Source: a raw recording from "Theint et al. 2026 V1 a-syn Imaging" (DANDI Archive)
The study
Lewy body dementias involve alpha-synuclein aggregates in cortical neurons and impaired visual perception. The authors injected primary visual cortex (V1) of Thy1-jRGECO1a mice with alpha-synuclein pre-formed fibrils, which seed aggregates, or a control solution, and imaged them awake through a cranial window over the following months.

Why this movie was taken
It is one of many recordings collected to compare spontaneous and visually evoked activity. This one is spontaneous activity in front of a black screen, 2 months after injection, in an awake head-fixed mouse; the file does not say which injection it got. Upper layers of V1, exact depth not given. jRGECO1a brightens in neurons and their processes when they fire; it does not report aggregates. Left: fluorescence. Right: rise above baseline (dF/F against each pixel's 30th percentile), black 0% to white +74%, same field; faint flickering grain is photon noise. Pixels 1.1 µm, each panel about 410 µm wide. A 59.6 s excerpt late in a 3000-frame, 10 Hz recording; 4 raw frames averaged (0.4 s per frame), so brief events are blurred. Frames rigidly aligned; motion in depth remains. No stimulus.

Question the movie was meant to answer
Which neurons are active without visual stimulation, how often, and are they active separately or together?

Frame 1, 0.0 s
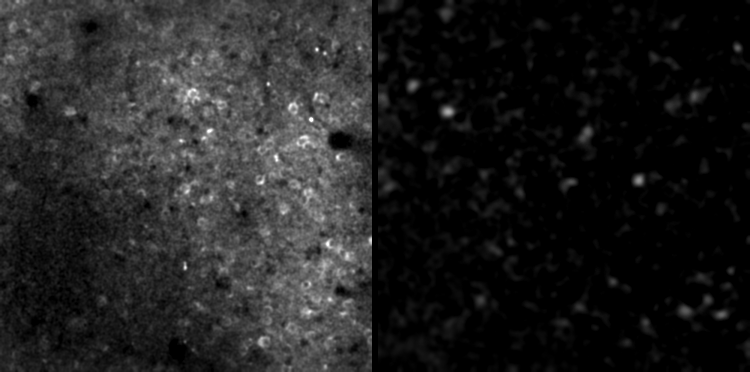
These are excitatory neurons, mostly pyramidal cells, in the upper layers of visual cortex, packed into a mesh of dendrites and axons (neuropil). When a neuron spikes, voltage-gated channels admit calcium, jRGECO1a binds it and brightens, then fades as calcium is pumped out. In V1 of Thy1-jRGECO1a mice the half-decay after visual responses is only about 0.11–0.18 s (PMC6181368, anaesthetised), so a short burst can rise and largely fade within one or two 0.4 s frames. Many cell bodies appear as rings because the sensor fills the cytoplasm and is largely kept out of the nucleus. The round dark gaps are probably blood vessels, whose plasma carries no sensor. Some compact, very bright specks are probably sensor trapped in lysosomes, known in these lines (PMC6181368), or autofluorescent lipofuscin; they do not report alpha-synuclein.

Without a patterned stimulus, recurrent, thalamic and arousal-related inputs still drive V1 in awake mice. The recording asks which cells this recruits, and whether together or alone. In another cortical area, fibril seeding raised spontaneous activity and synchrony months later (PMC8643497), but this animal's injection is unknown.

At this moment the network is in a sparse state. A few soma-sized spots stand above baseline, one right of centre, two at the upper left and a loose group at the lower right, while most cells and the neuropil stay near baseline. One frame cannot show whether these cells fired together or are caught mid-decay.

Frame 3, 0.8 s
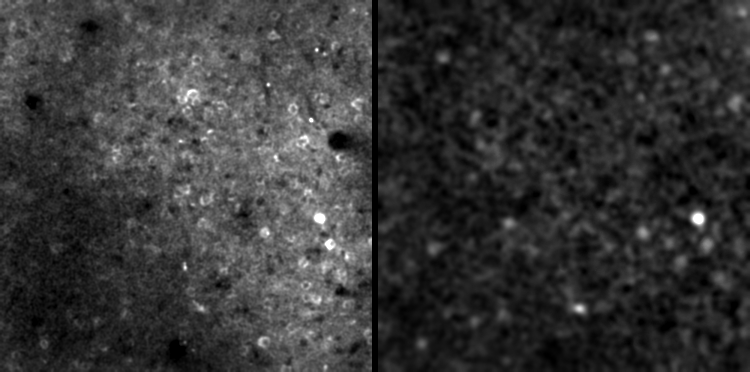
One neuron at the right, below the large vessel, has probably just fired a burst. Its soma was inconspicuous at 0.4 s, and by 0.8 s it is among the brightest in the field, at the top of the dF/F scale. That jump, far beyond the flicker, fits rapid calcium entry during several closely spaced spikes. The soma looks filled rather than ringed, perhaps because its signal saturates the display or the plane grazes its cytoplasm. A smaller soma or process at lower centre also brightens, while nearby cells rise only weakly, so this is not a strong local ensemble.

The neuropil rises by roughly a tenth across the whole field, probably shared activity in axons and dendrites. The compact, calcium-insensitive-looking specks barely change over the same step, which argues against more light reaching the detector or a large shift in depth. The spots at 0.0 s have faded within 0.4 s, as this fast sensor allows after a brief burst, although a small focus change cannot be excluded for the faintest of them.

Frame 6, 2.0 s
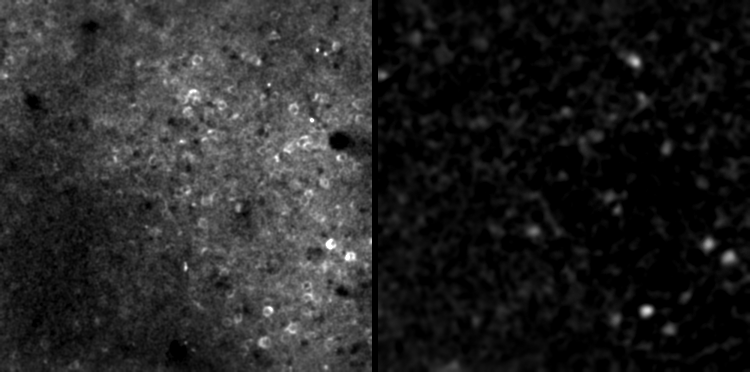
Activity passes between scattered neurons rather than recruiting them as one group. The neuron at the right falls from saturation at 0.8 s to a weak signal at 1.2 s and baseline by 1.6 s, consistent with a short burst followed by rapid calcium clearance. An upper neuron right of centre brightens at 1.2 s, peaks at 1.6 s and is fading by 2.0 s. Because the sensor would otherwise have faded, this longer course suggests continued or repeated spiking. A smaller cell below it is bright at 1.6 s only. A lower-right neuron appears at 1.6 s and remains elevated at 2.0 s. Cells this far apart, with different onsets and durations, probably receive partly separate drive.

A mid-left soma bright only at 1.2 s fits a single brief burst. By 2.0 s the neuropil has dropped broadly, to slightly below its usual level, while several lower-right somata are rising, so the population-wide signal and strong firing of single cells are not the same thing. Some rings sharpen slightly at the lower right, so a small movement in depth may add to the weaker signals there.

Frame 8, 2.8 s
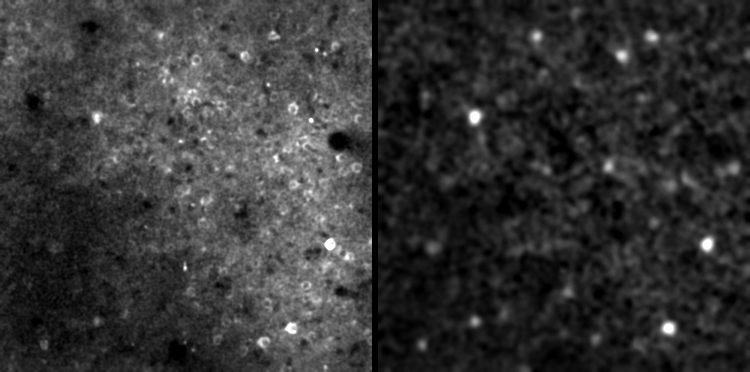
Two lower-right neurons, about 100 µm apart, stay active across this interval, so sustained firing now overlaps the brief events. Both somata climb from moderate signal at 2.0 s to strong signal at 2.4 s and hold it at 2.8 s. Because calcium should be clearing by then, they probably keep spiking. A third bright soma close to the lower of these is lost by 2.4 s, and another beside the upper one fades, so even near neighbours do not share one time course.

A second set follows in the upper field. An upper-left neuron goes from weak signal at 2.4 s to the top of the scale at 2.8 s, probably a burst, and three smaller signals strengthen near the top. Their near-coincidence could reflect shared input, as could the neuropil recovering from its 2.0 s low. But the ring cluster at upper centre breaks up while other rings appear, so depth movement may account for some weaker onsets and losses.

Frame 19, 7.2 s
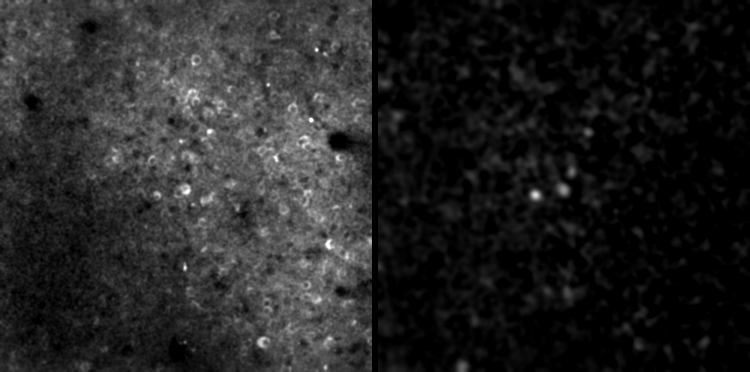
The network keeps handing activity from one small set of neurons to another, then falls quiet. The two sustained lower-right cells and the upper-left burster have returned near baseline by 3.6 s, so their spiking has stopped or slowed and calcium has been cleared. An upper-centre neuron is prominent at 3.2–3.6 s. At 4.0 s a mid-left cell saturates together with several central and right-hand cells, and it is still elevated at 4.8 s. The right-hand neuron that burst at 0.8 s then strengthens beside a neighbour at 4.8 s and saturates at 5.2 s, and the lower-right neuron active at 1.6–2.0 s fires strongly again at 5.6 s. At 6.4 s several distant somata, led by one at the centre, are bright together and the neuropil is raised, probably reflecting partly shared input.

At 7.2 s most of that activity is gone, leaving a few signals near the centre. The brightest belongs to a cell also active at 4.0–4.4 and 6.4–6.8 s. So at least three neurons have been re-engaged within seconds. The neuropil drop probably means that synaptic drive has waned; it is slightly deeper on the right, where a small tilt or depth shift could contribute.

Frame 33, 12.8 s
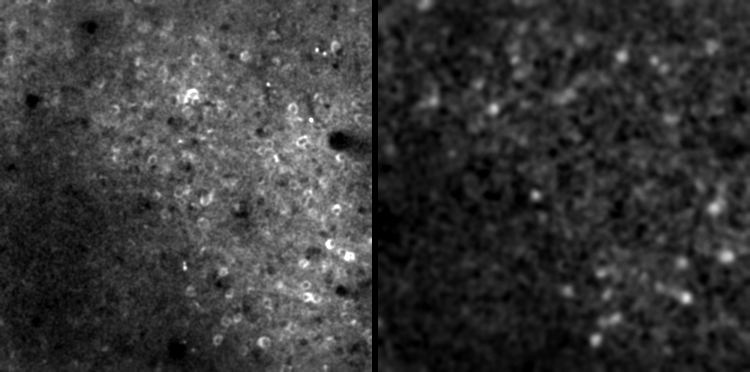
V1 first shows more strong firing in small, changing sets of neurons, then a weaker but more widespread activation. At 8.0 s three separated neurons in the upper field are bright together, and all have faded by 9.2 s, while a neighbour of one strengthens. At 9.6 s the central neuron that led the 6.4 s group fires strongly again. At 10.0 s an upper neuron right of centre reaches the top of the scale, joined by a smaller cell below it, a cell right of centre and a lower-right neuron; the upper and lower-right cells also overlapped at 1.6–2.0 s, so part of one set may have been recruited twice. By 10.8 s these give way to a signal beside the large vessel and a soma well below it, whose resting ring now looks filled. That soma is one of the two that fired persistently at 2.4–2.8 s.

The neuropil falls to a low at 11.6–12.0 s, though an upper neuron right of centre brightens at 12.0 s and saturates at 12.4 s. By 12.8 s many somata at the top and lower right rise moderately with the neuropil, which reaches one of its highest levels. This suggests shared synaptic or arousal-related drive producing modest firing in many cells, although a small depth shift could contribute to some faint onsets. The near-central cell bright at 7.2 s is active again.

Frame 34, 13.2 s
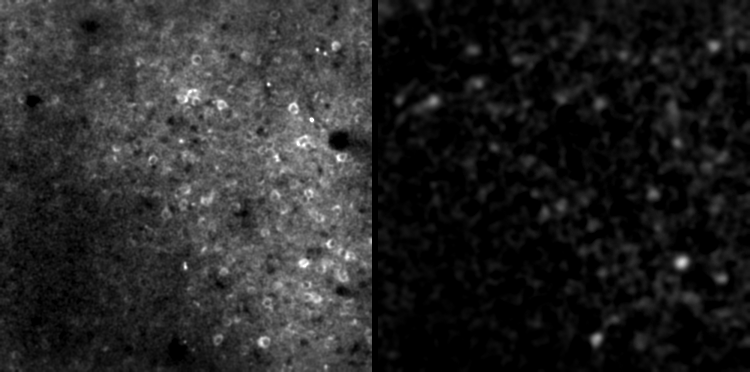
The broad activation at 12.8 s ends within 0.4 s, leaving one lower-right neuron as the clearest case of firing. Its soma climbs from moderate to strong dF/F and its faint ring becomes a bright profile while the neuropil around it falls. That opposite course fits continued or renewed spiking. A cell near the bottom edge holds its signal, either still firing or not yet cleared of calcium.

Three right-hand somata bright at 12.8 s drop sharply, but each keeps a dim profile in the same place, as expected when calcium leaves a cell that was briefly active. The fall is fast, yet this sensor can lose most of its signal in one 0.4 s step. The neuropil falls by about a tenth while the compact bright specks hardly change, so waning synaptic drive explains the collapse better than a shift in depth. The 12.8 s event therefore remains a plausible brief activation of many cells by shared input. Several faint new signals, including one just below the active neuron, are too weak to separate firing from a small focus change.

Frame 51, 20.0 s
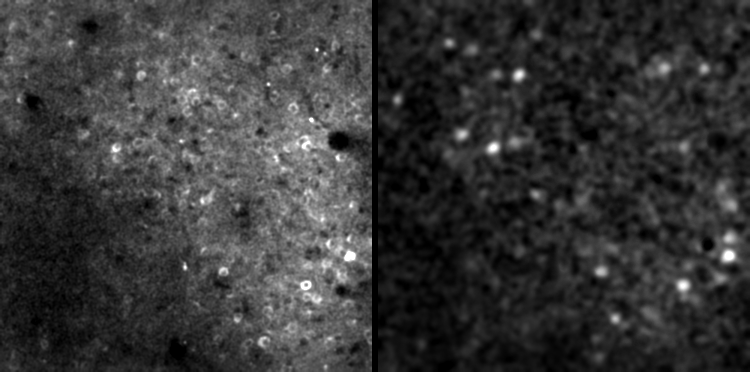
Small groups of V1 neurons fire together, separated by near-silence, and each group has largely different members. After two brief upper-left bursts at 13.6 s and a modest, mostly upper-field rise at 14.4 s, activity almost stops at 15.2 and 16.0 s. At 16.4 s a neuron right of centre saturates with a lower-right cluster and a few upper-left cells. Several of these cells are those faintly lit at 0.0 s, so a set may have been re-engaged; however, the resting texture elsewhere also changes in this frame, so a small depth shift may have revealed some of them.

That group is gone by 16.8 s. At 17.6 s two adjacent central somata reach the top of the scale alongside several cells to their right, as the neuropil rises. Many resting rings, including the upper-centre cluster, keep their profiles, so real co-firing under partly shared input is likely. One of the pair also fired at 6.4 and 9.6 s, and another participant was active at 14.4–15.6 s.

By 18.4 s V1 reaches a deep lull, about 12% below the usual neuropil level. At 20.0 s upper-left and lower-right neurons are strongly active, about ten in all, as the neuropil recovers. A lower-right soma bright at 17.6–18.0 s now sits below its own baseline, but its crescent is still in view; it has simply stopped firing. Focus may have shifted slightly at 20.0 s, so the weaker members are less certain.

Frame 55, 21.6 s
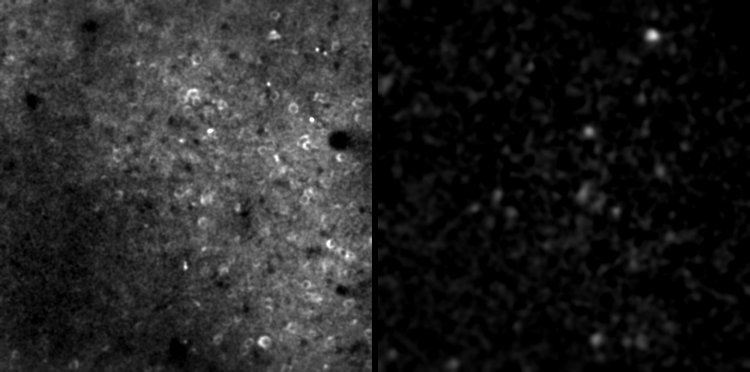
The co-active group from 20.0 s disperses, a few neurons fire in sequence, and V1 then falls nearly silent. Most upper-left cells drop out by 20.4 s. One of the two brightest lower-right neurons keeps its ring as it fades to baseline by 20.8 s, fitting real firing followed by calcium clearance. The other loses most of its signal within 0.4 s, but its dimmer profile stays in place and the crescent-shaped neighbour beside it does not change. That also fits the end of a burst.

A neuron above the large vessel is active at 20.4–20.8 s, while a soma below the field's centre, already moderately active at 20.0 s, climbs to strong by 20.8 s and is still strong at 21.2 s, suggesting continued spiking. A mid-left cell peaks at 21.2 s.

At 21.6 s neuropil and nearly all somata drop together. The sustained soma falls back to a dim but visible ring, so it has stopped firing rather than left the plane. A compact bright speck near the upper-centre cluster sharpens at the same moment, so a slight depth shift accompanies the lull. Against this fall, a triangular soma near the top, its shape typical of a pyramidal cell, brightens, probably a burst.

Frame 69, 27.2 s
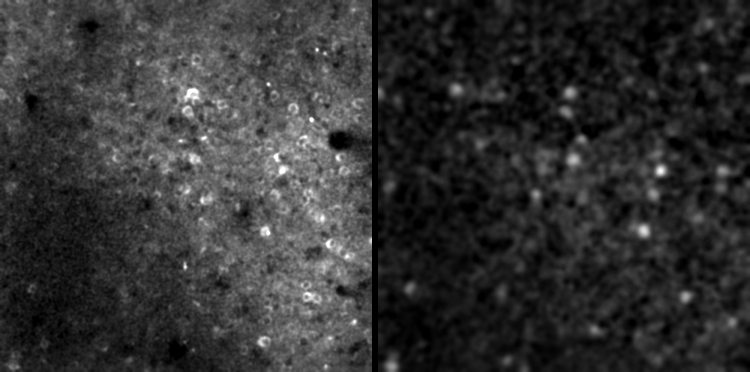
One central neuron fires the strongest event of this interval, then V1 falls almost silent before a broader, weaker activation. That soma, one of the central pair active at 17.6 s, is strong at 22.0 s and saturates by 22.4 s, and the upper-centre rings keep their profiles, so a real burst is more likely than a focus change. By 23.6 s its signal has cleared. A neuron up and to its right has meanwhile stayed strong from 22.8 to 23.6 s, even as the neuropil becomes very dark, suggesting continued or renewed spiking. It too is at baseline by 24.4 s. The lull lasts from about 23.6 to 24.8 s and is as deep as the one at 18.4 s, roughly 10–12% below the usual level.

A soma right of centre fires at 25.2 s with a lower-right cell and weak upper-left signals, a combination close to part of the 16.4 s group. It may be a recurring set, or the same small focus shift revealing the same cells. A second lull follows. By 27.2 s many scattered somata rise moderately with the neuropil, including the 22.4 s burster, apparently re-engaged. Shared input is plausible, though new rings at upper centre suggest some depth movement.

At the lower right, three close neighbours are the clearest local signals in turn at 23.6, 25.2 and 27.2 s, so proximity does not ensure co-firing, unless focus selects among them.

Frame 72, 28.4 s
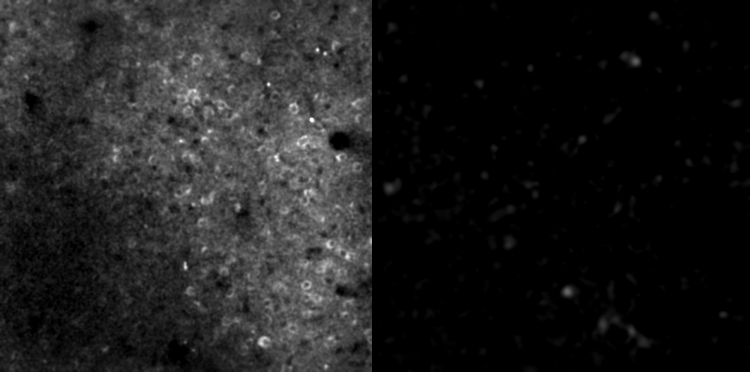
One upper-field neuron, right of centre, fires the strongest event here, and then signal collapses across the whole field. Its soma rises from near baseline at 27.2 s to the top of the scale at 27.6 s and stays there at 28.0 s, probably a burst with continued spiking; only a weak remnant is left at 28.4 s. The same neuron saturated at 1.6 and 10.0 s, so it is repeatedly engaged at long intervals. Several scattered cells join moderately at 28.0 s, including a mid-left pair. A lower-centre soma that appears then is the clearest signal at 28.4 s, so it is still firing or not yet cleared of calcium.

Most somata bright at 27.2 s were already quiet by 27.6 s although the neuropil stayed raised. With this sensor such a change needs only brief firing, and it shows that a different set of cells fired in each 0.4 s step under similar overall drive.

At 28.4 s neuropil and most somata fall together, to nearly the level of the lull at 24.4 s. The specks, which carry no activity signal, do not dim with it, so a synchronous loss of input is more likely than reduced light collection. A slight depth shift probably accompanies the drop, because some specks sharpen.

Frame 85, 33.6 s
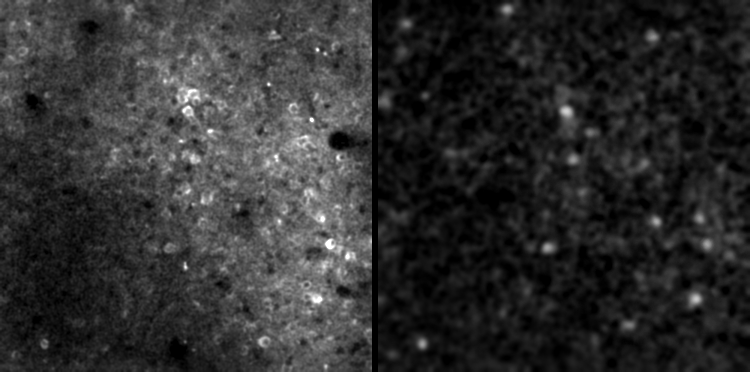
V1 alternates between brief multi-neuron activations and near-silence. As the neuropil recovers at 30.0 s, an upper-centre soma brightens into a strong ring, and a central soma and a lower-centre soma also rise. By 30.4 s the upper-centre ring has faded, while the central soma right of the midline saturates and another at the top right becomes strong. Their distance apart and the raised neuropil suggest partly shared input. By 31.2 s nearly all are quiet, while a different soma below the centre is active.

A compact spot below the upper-centre cluster, bright at 29.6–30.0 s, 32.0 s and through the deep lull at 32.8–33.2 s, is probably not a firing neuron. It is only about 5 µm across, is very bright at rest, and waxes and wanes in step with another speck, mostly when the neuropil is low. Trapped sensor or lipofuscin passing through focus explains it better.

At 33.6 s a member of the upper-centre cluster brightens strongly and keeps its ring, fitting real firing. Scattered cells, mostly lower right, join as the neuropil rises, including a lower-left soma whose ring strengthens.

Most rings persist from 32.0 to 32.8 s despite the neuropil drop, and the specks do not dim. Waning input is therefore a better explanation of this lull than movement or reduced light collection.

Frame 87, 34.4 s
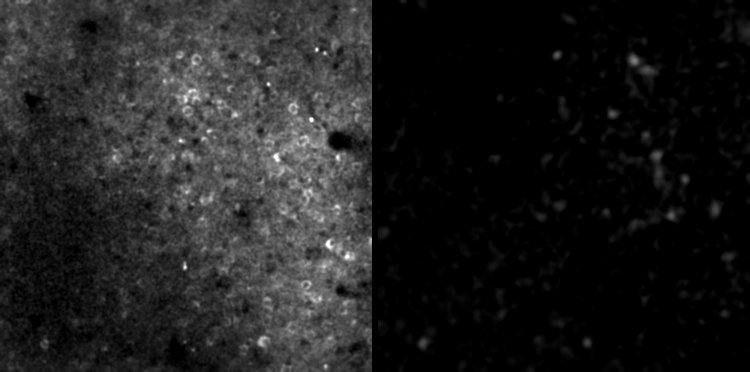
V1's mixed activation ends almost at once: most of the scattered somata lit at 33.6 s drop out by 34.0 s, and by 34.4 s neuropil and nearly all cells are at or below baseline. The upper-centre neuron outlasts them. Its dF/F stays strong at 34.0 s as the neuropil weakens, then falls to near baseline by 34.4 s while its dimmer ring remains visible. That fits real firing followed by calcium clearance, supporting the earlier reading of this cell.

The lower-left soma signals at 33.6 s, is lost at 34.0 s and weakly returns at 34.4 s. Its ring dims and brightens but never disappears, so renewed firing is as likely as movement in depth. The cell left of lower centre also fades within 0.4 s, which this fast sensor allows. At 34.4 s the strongest of the weak remaining signals belongs to the upper neuron, right of centre, that burst at 27.6–28.0 s; it is too faint to tell a few spikes from a small focus change. Waning shared input probably accounts for most of the neuropil drop, and the compact specks show only a slight depth shift.

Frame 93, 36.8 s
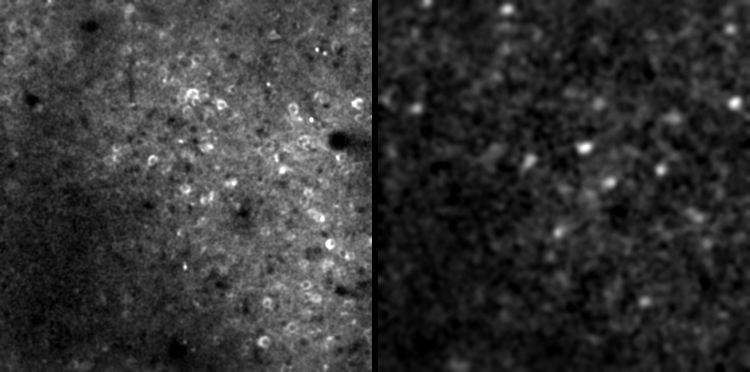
V1 leaves the lull through a few separate neurons, then enters a broader, mixed activation. After the near-silence at 34.8 s, the neuropil recovers at 35.6 s and a soma right of centre becomes strongly active. Its signal then declines over the next 0.8 s, slower than the sensor alone would require, so a little firing probably continues. A lower-centre soma is equally bright at 35.6 s and loses its dF/F by 36.0 s, but its ring stays visible and dims further over the next frames. That is a short burst followed by calcium clearance. A near-central cell is active at 36.4 s.

At 36.8 s about ten scattered sites brighten with the neuropil, led by a soma near the centre and one at the right edge, while the two earlier cells are quiet. This is one of the largest simultaneous counts so far, so partly shared input is plausible. Some depth movement also contributes: several rings and a capillary-like dark line at upper left become clearer, while an upper ring fades. Locomotion or arousal could both move the brain and drive V1, as known in awake mice, but behaviour is not shown here.

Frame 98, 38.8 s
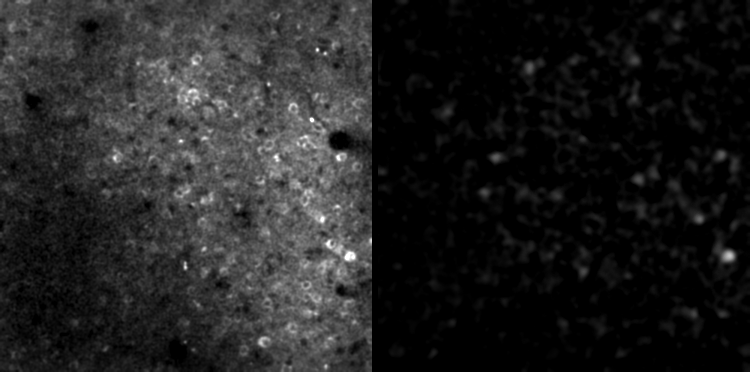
V1's activity contracts to a few right-hand neurons, which fire in turn before a quiet lull. At 37.2 s the right-edge cell above the large vessel and a lower-right soma both saturate the dF/F scale. The right-edge cell was already strong at 36.8 s and stays so through 37.6 s, which requires continued spiking with so fast a sensor. The lower-right soma, the neuron that also fired at 2.4–3.2, 10.8 and 17.6 s, has weakened by 37.6 s. Both are near baseline by 38.0 s with their resting profiles still visible, fitting real bursts followed by calcium clearance. A close neighbour of the lower-right cell brightens into a filled soma only at 38.4 s and outlasts the lull at 38.8 s, so it probably fired separately.

The central somata lit at 36.8 s were quiet by 37.2 s, consistent with one brief shared activation that only the right-edge cell prolonged.

At 38.4 s a soma right of centre is active too, together with the lower-right neighbour; by 38.8 s its signal has gone and its ring is dim but present. The neuropil falls at the same time while most rings persist and the specks do not dim, which points to waning input rather than reduced light collection.

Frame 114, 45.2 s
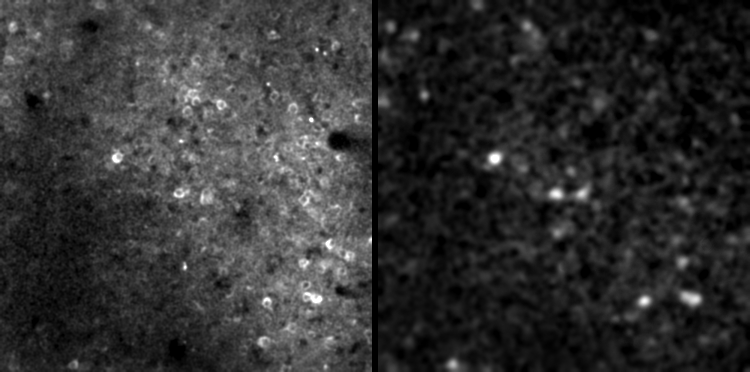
V1 cycles from a deep lull through a string of single-neuron bursts, then into two broader activations. At 40.0 s neuropil is near its floor. The lower-right soma that outlasted the 38.8 s lull has faded, while its close neighbour is the brightest signal left, a handover between adjacent cells.

By 40.8 s several upper-field neurons and one below the centre are active as the neuropil recovers, and at 41.2 s the upper one, left of the upper-centre cluster, saturates. It also fired at 8.0–8.4 s. Strong firing then moves to a far lower-right soma at 41.6 s, a central one at 42.4 s, and at 43.2 s the right-hand neuron that burst at 0.8 and 5.2 s. The cell below the centre, its profile kept, brightens again at 43.2 s and was probably re-engaged. Most of these cells are quiet by 44.0 s. With a sensor this fast, each appears to be a separate brief burst.

At 44.4 s about nine sites in the upper and central field brighten together. A mid-left soma saturates at 44.8 s and stays saturated at 45.2 s, when two neighbouring central cells and a lower-right group join with raised neuropil. The mid-left and central cells had visible resting rings, so co-firing under partly shared input is plausible. New upper-left rings show that small depth movement also contributes, especially to weaker signals there.

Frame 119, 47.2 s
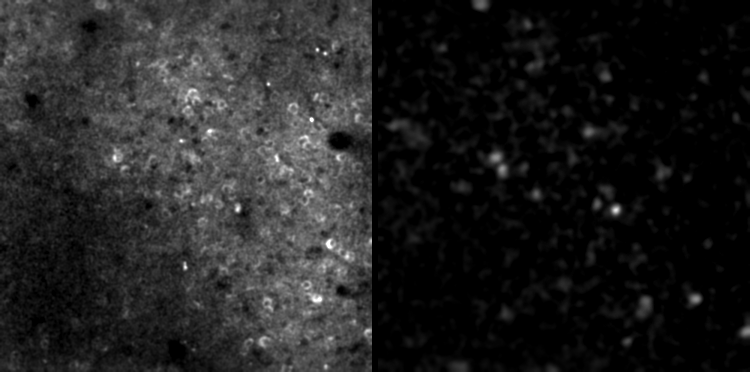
Two distant neurons light up together twice within 1.6 s, while other cells take brief separate turns. The mid-left soma and a lower-right soma, both strong at 45.2 s, drop by 45.6 s, return moderately at 46.4 s and reach the top of the dF/F scale at 46.8 s. The lower-right soma's ring dims at 45.6–46.0 s but stays visible, then brightens again, as expected if it stopped and resumed firing. Recurrent or other shared drive could re-engage both cells, though two coincidences are few. The central pair does not return with them; its signal is lost within 0.4 s while dim outlines remain, fitting one brief burst.

Between these events a lower-right neuron is active at 45.6 s. Two compact spots also stand out, one below the upper-centre cluster at 46.0 s and one right of centre at 47.2 s, both against low neuropil. They are only a few micrometres across and bright at rest, so they are probably trapped sensor or lipofuscin sharpening with a slight depth shift, not spiking somata. By 47.2 s the neuropil falls again, and the two partner neurons fade with it.

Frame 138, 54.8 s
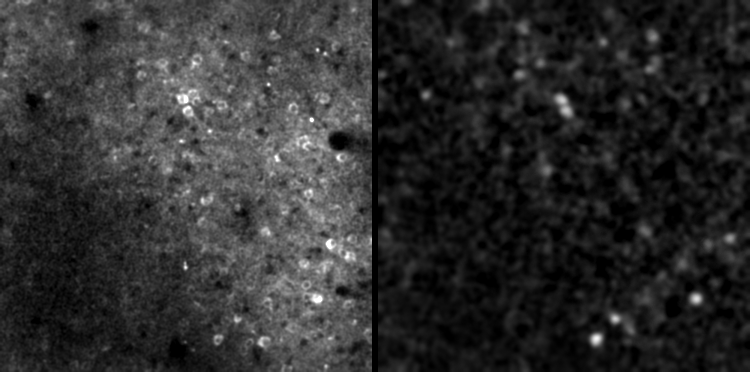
V1 passes strong firing between single, widely separated neurons, punctuated by two small group activations. At 47.6 s a lower-right neuron saturates as upper-left cells brighten. At 48.4–48.8 s an upper neuron left of the upper-centre cluster saturates, as it did at 8.0 and 41.2 s, and is back to baseline by 49.2 s. At 49.6 s another lower-right neuron turns from a ring into a filled profile and then clears. Resting rings before and after mark these as real bursts.

At 50.4 s about nine sites light up, including a right-of-centre neuron and a lower-right one that saturate, although the neuropil is low. At least five of these cells belonged to the 16.4 s group, so this may be a recurring ensemble; ensembles do recur in spontaneous activity of mouse visual cortex (PMC8376248). But the fine resting texture also matches between the two moments, so the same small depth step could have revealed the same cells.

A lull follows, broken at 51.2 s mainly by the compact speck below the upper-centre cluster. At 53.6 s an upper-left soma appears beside its vessel without a visible resting ring, so focus may contribute, and a profile about 10 µm from the speck is bright. By 54.8 s two touching upper-centre neurons brighten alongside three lower-right cells, one of them the neuron that saturated at 47.6 s; the other two have newly visible profiles, weakening the case for co-firing.

